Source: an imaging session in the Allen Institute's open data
# Ten VIP cells on their second day with a set of pictures

When an expected picture fails to appear, VIP interneurons in mouse visual cortex become active. This has been described as a general surprise signal that says nothing about which picture is missing. The ten VIP cells recorded here do not quite fit that description. Their response to the same blank screen was on average twice as large after four of the pictures as after the other four, and the state behind this difference took about three seconds to build.

The mouse had met these pictures in only one earlier session. Five cells ramped up between pictures, as VIP cells do with long-familiar ones. The other five began the hour responding as if the pictures were new, and ended it responding mainly to their absence. That may be learning, or a change in the mouse's state.

## The circuit and the experiment

VIP cells are inhibitory neurons named after the vasoactive intestinal peptide they make. Other work has shown that they chiefly inhibit somatostatin (SST) interneurons, which inhibit the dendrites of pyramidal cells and also inhibit VIP cells in return. Active VIP cells can therefore loosen the brake on a patch of cortex. Running excites them, and high-contrast stimuli tend to suppress them (Millman and colleagues, eLife, 2020). Experience matters too. Novel pictures drive VIP cells, whereas familiar pictures suppress them, and the cells then ramp up between pictures and during omissions (Garrett and colleagues, eLife, 2020).

This session from the Allen Institute imaged the calcium indicator GCaMP6f in layer 2/3 of primary visual cortex, 175 micrometres deep, in a six-month-old female mouse. She had been trained, with a different set, to lick when a picture changed, and had met omissions in five earlier sessions. On this day the spout was withdrawn and nothing could be earned. For an hour, natural pictures appeared for a quarter of a second each, separated by half a second of grey. One of eight pictures repeated until another replaced it, which happened 356 times. On 220 occasions a picture was left out. Five minutes of grey came before and after. The mouse was far from idle: she ran for 84% of the hour, typically at 31 cm/s.

Activity is given as a percentage of each cell's resting signal. That signal includes a large constant background, so the percentages understate the true changes. Bands and bars in the figures are standard errors. No SST or pyramidal cell was recorded, so every mechanism below is an inference.

## Half the cells lead the picture and half follow it

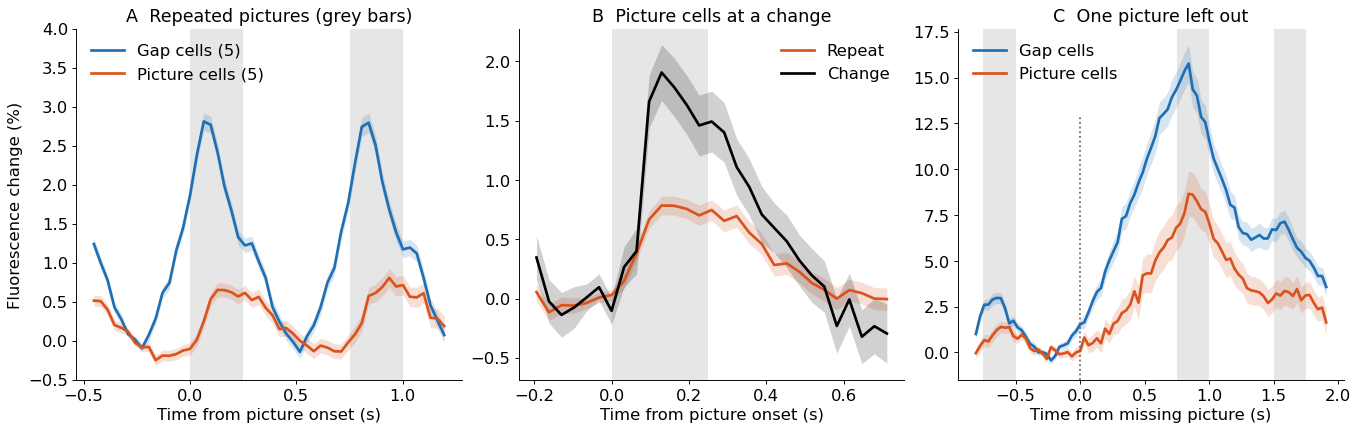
Five cells, called gap cells here, began to brighten about a quarter of a second before each picture. They had gained 1.9% by the time it appeared, peaked within the next tenth of a second, and fell while it was still on the screen. The other five, called picture cells, did not ramp up in the ordinary gap. They rose within about a tenth of a second after the picture arrived, by 0.7% on average. The same five cells leaned most towards the gap in both halves of the hour, although ten cells are too few to tell two types from the two ends of a continuum.

A change of picture roughly doubled the picture cells' response, to 1.6%, and the increase was gone by the next showing. Changes also made the mouse slow a little, by 2.4 cm/s on average. On the 95 changes when she held her speed the increase was smaller and not reliable, so movement may contribute to it. The gap cells' ramp was a little smaller just after a change, at 1.4%, a borderline difference.

A likely explanation is that each picture sends VIP cells both excitation, through nearby pyramidal cells, and inhibition, through SST cells. Inhibition would win in the gap cells, which recover as it fades. Excitation would briefly win in the picture cells, especially when a fresh picture recruits inputs that have not yet adapted.

## An omission lets the ramp run on

When a picture was left out, nine of the ten cells responded reliably. The ten rose by 9.7% on average, with individual cells ranging from 2% to 37% around a median of 5%. Over the same interval on ordinary showings they rose by 0.5%. The climb began before the missing picture was due, passed that moment without a step, and ended 0.09 seconds after the next picture arrived.

The cells joined in a consistent order. Gap cells reached half their rise between 0.21 and 0.42 seconds after the picture was due. Picture cells were about 0.2 seconds later on average, although one overlapped with the gap cells. The order was similar in two separate halves of the omissions (rank correlation 0.77).

Pooled over all pictures, the response did not grow with the number of repeats before it (rank correlation 0.03), as a strengthening expectation might, but this hides opposite trends described below. A second omission within four seconds gave a smaller average response, 6.7% against 10.3%, but the difference was within chance. Omissions did not detectably alter the mouse's pupil, speed or rate of rapid eye movements.

These results suggest release from suppression more than a timed error signal. They agree with electrical recordings in the same task, in which visual cortical neurons ramp straight through the moment of omission (Nitzan and Buzsáki, Science Advances, 2025). The cells were not merely returning to their usual level on grey, however. Early omissions peaked at 16%, against an average of 5% in the opening grey period, and late ones at 21%, against 11% in the closing period. The release seems to overshoot, like a rebound.

## The preceding picture sets the size of the response

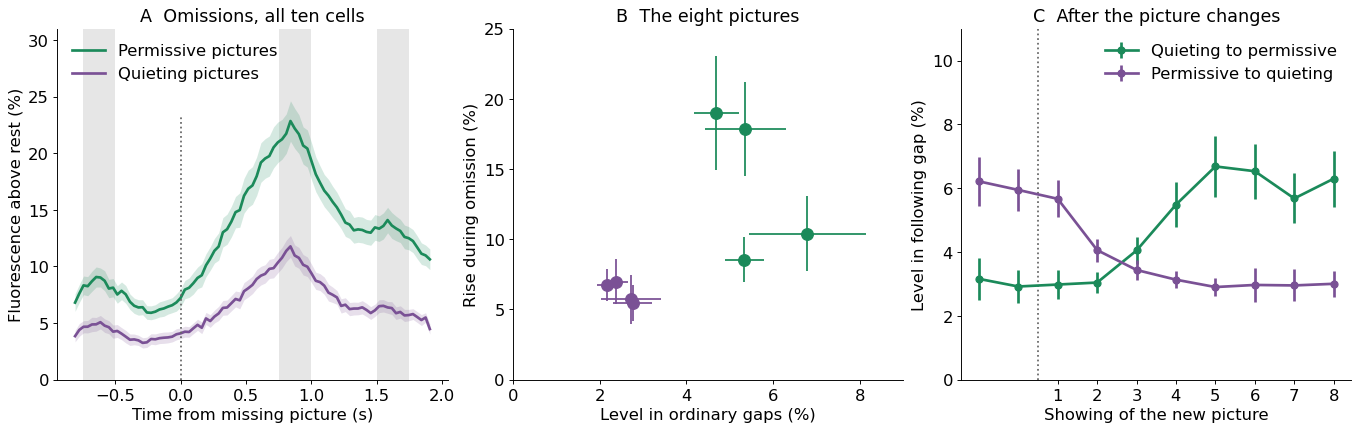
The screen is identical in every gap, yet the cells' activity in the gap depended on which picture was being repeated. Four pictures, called permissive here, left the population at 5.5% above rest. The other four, called quieting, left it at 2.5%. All ten cells showed a difference in this direction, and the same two sets of four emerged from two separate halves of the data.

This division was drawn without using the omissions, and it predicted them. The cells rose by 13.6% when a permissive picture was left out and by 6.2% when a quieting one was (103 and 117 omissions; p < 0.001 against shuffled picture labels). Across the eight pictures the rise ranged from 5% to 19%. Two permissive pictures supplied most of the effect, and the other two gave only 9 to 10%. Picture cells were proportionally the more sensitive group, at 10.5% against 2.1%. Gap cells gave 16.6% against 10.4%.

The activity of the ten cells during a single omission identified the missing picture 27% of the time on held-out trials, where chance is 12.5%. Running, pupil, gaze and brain movement together managed only 14%, and allowing for them left the picture effect in place. Light leaking from the screen cannot explain a difference measured while the screen is grey.

The effect has limits. Picture identity explained only about a tenth of the variation between omissions. The difference was clear in the second half hour (17.0% against 7.0%) but not reliable in the first (8.2% against 5.5%). And the cells already identified the picture 23% of the time just before the omission began.

Earlier work on this task found that VIP cells carry no information about the picture preceding an omission (summarised in iScience, 2025, PMC11787536). This session differs, but that need not mean that the cells predict a particular picture. More probably each picture leaves this patch of cortex in a more or less excitable state, and the omission amplifies that state. A guess is that the quieting pictures drive the local SST cells hardest. The pictures themselves were not available, so the responsible feature is unknown.

## The permissive state takes several showings to build

The cells did not adopt a new picture's level at once. Across 100 switches from a quieting to a permissive picture, activity in the gap stood at 2.9% before the switch and stayed at 3.0% after both the first and second showings. It then climbed through 4.1% and 5.5% to 6.7% after the fifth, about three seconds after the change. The gap cells led and the picture cells followed. The climb also appeared when the mouse ran throughout, but it was uneven, and ten switches supplied about two-thirds of it.

Switches in the other direction acted sooner. Activity went from 6.0% to 5.7%, 4.1% and 3.4% over the first three showings. That fall could be largely the fading of the calcium signal, which had a time constant of 0.5 to 1.5 seconds in these cells. The delayed rise cannot be explained that way, and it remained after allowing for this decay.

The omission response followed the same course. Within three seconds of a change it was about 9% for both kinds of picture. Later it was 16% for permissive pictures and 5% for quieting ones (p = 0.003 for the divergence). Repetition therefore does matter, in opposite directions that cancel when the pictures are pooled.

One possible mechanism is that a new picture recruits strong inhibition, which then adapts over several showings and uncovers whatever excitation that picture supplies. Another is that VIP cells gradually gain the upper hand in their mutual contest with SST cells. Either would give the circuit a memory of the last few seconds of vision.

## The picture cells change their responses within the hour

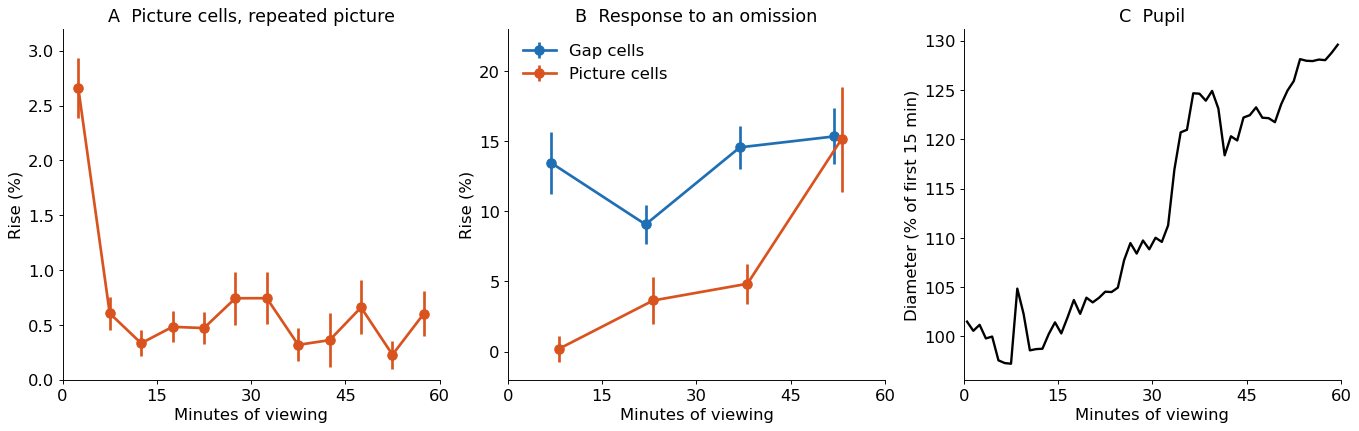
In the first five minutes, each repeated picture raised the picture cells by 2.7%. For the rest of the hour the figure was 0.5%, and all five cells showed the decline. Their response to omissions moved the opposite way and much more slowly. Over successive quarters of an hour it averaged 0.2%, 3.6%, 4.8% and 15.1%. Much of the late increase came from occasional very large responses, as the median rose only from 0.2% to 3.6%. One cell supplied half of the last quarter's total, and the other four averaged about 10%.

Four of the five gap cells needed no such warm-up. They ramped between pictures and responded to omissions within the first five minutes. The group's average omission response was 13.4% in the first quarter and 15.3% in the last, but it held steady only because changes cancelled. One cell's response more than doubled, while two cells that were growing dimmer lost most of theirs.

The picture cells' shift resembles the known difference between novel and familiar pictures, compressed into one unrewarded hour. It is tempting to think that half of this population had made the transition after a single session and the other half was completing it. That is a guess. Any pictures might excite these cells at first after five minutes of grey, and no familiar set was shown for comparison. The slower change has two serious rival explanations.

The first is the mouse's state. Her pupil widened by 25% between the first and last quarters, and her running became more stop-and-go. Early on she slowed by 7 cm/s after a change, as though still expecting water, and later by 2 cm/s or less. The picture cells were also about three times as active on the closing grey screen as on the opening one, with no picture to miss. The growth in omission responses held when only running trials were compared, but slow changes in arousal or motivation cannot be separated from experience in one session.

The second is drift in focus. Over the hour the resting brightness of some cells halved and that of others doubled. Drift is unlikely to be the whole explanation, because it should scale a cell's picture and omission responses in the same direction. Also, the two picture cells whose brightness changed by less than 15% still went from no omission response to 9.6%.

## Rare bursts bind the picture cells together

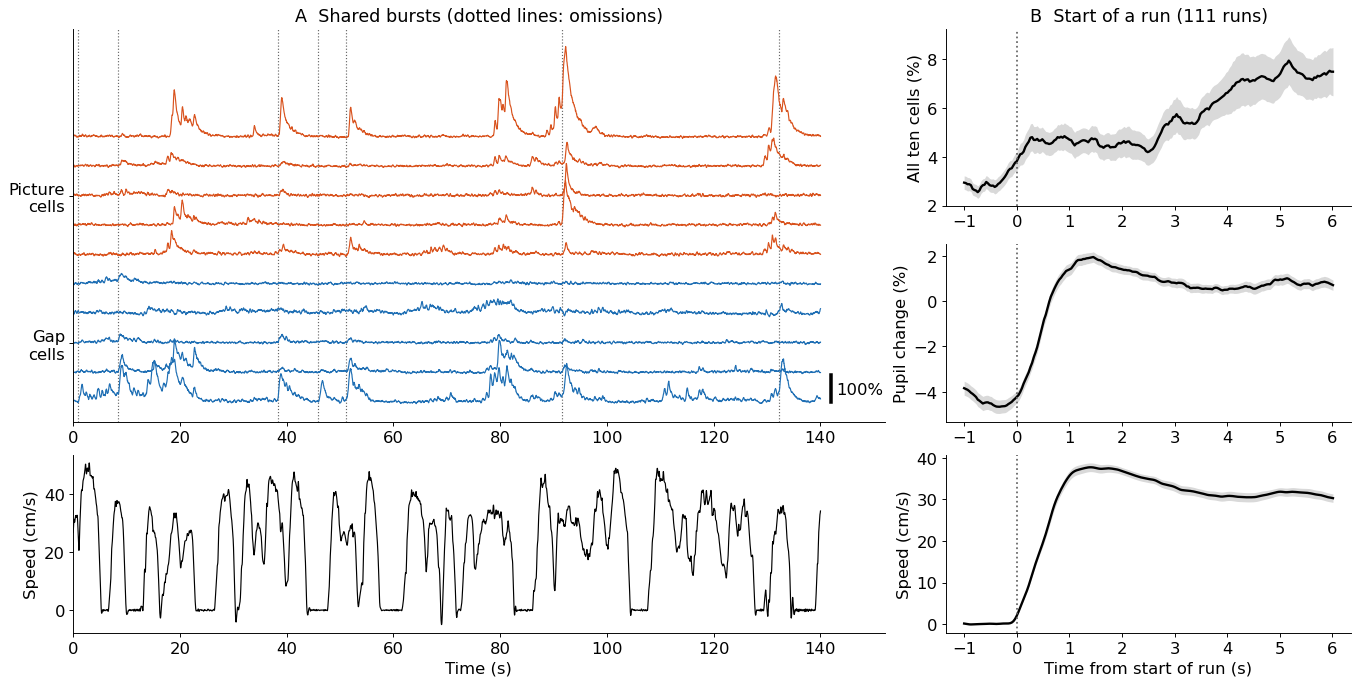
The averages hide how episodic these cells were. The largest tenth of the omission responses supplied 40% of the total. Forty times in the hour, at least five cells stood more than 20% above rest together, typically for about a second. This state filled 1.3% of the time, whereas independent cells with the same responses to pictures and omissions would have reached it about 0.1% of the time.

Seventeen of the 40 bursts began within 1.1 seconds of an omission, a window that covered only 7% of the hour. Thirty-two came during permissive pictures, which covered half of it. The largest burst of the whole session came when the pictures stopped for good. The population reached 83%, subsided over two seconds with no picture to suppress it, and then surged to 111%. Both peaks coincided with the mouse braking, which was not true of bursts in general.

The picture cells formed the core of this shared activity. After allowing for stimuli and behaviour, their fluctuations had an average pairwise correlation of 0.42. The figure was 0.17 among gap cells and 0.15 between the groups. Of all 252 possible sets of five cells, the picture cells were the most tightly linked, although they had been grouped only by response timing. They stayed linked on the closing grey screen (0.44), but had been less so on the opening one (0.21). The brain moved no more than usual during bursts, and the two closest neighbours correlated at only 0.11, which argues against movement or shared light as the cause.

The picture cells may share input from one local pyramidal network, or may amplify each other by silencing the same SST cells. If so, the disinhibition they provide would arrive mostly in rare episodes, favoured when the right picture is followed by a pause.

## Running raises activity, but the cells do not track speed

VIP cells are well known for following locomotion, and nine of these ten were more active when the mouse ran. The population averaged 5.5% during running and 3.1% during stops. Faster was not better, though. Activity was 6.3% at 15 to 32 cm/s and only 4.1% above 39 cm/s. Its overall correlation was 0.02 with speed and 0.09 with short-term changes in pupil size, while speed and pupil correlated with each other at 0.53.

The cells also took longer than the body to reach their peak. In 111 sustained runs, speed and pupil peaked about 1.4 seconds after the start. The cells stepped promptly from 2.9% to 4.5%, held there for over two seconds, and then climbed to 7.3% at four to six seconds, when speed and pupil had already eased. Ten runs supplied about 70% of the late climb, but it persisted in runs that contained no omission.

Running more than doubled the gap cells' ordinary ramp, from 0.9% to 2.3%, but it was not needed for the omission response. The population rose by 6.1% in the 19 omissions when the mouse stood still. Most of these fell in the second half hour, when omissions during running gave 14%, but they are too few to establish a difference.

Acetylcholine released during movement is thought to excite VIP cells, and could produce the prompt step. The later climb might reflect a slower modulatory action, or the same gradual build-up in the local circuit that follows a permissive picture. In a mouse that rarely rested for more than a few seconds, such drive may have stayed high throughout. That would leave recent visual history as the better guide to when her VIP cells became active. On held-out stretches of the hour, the sequence of pictures and omissions accounted for 16% of the variation in population activity, and the measured behaviour alone for almost none. Most of the variation remains unexplained.

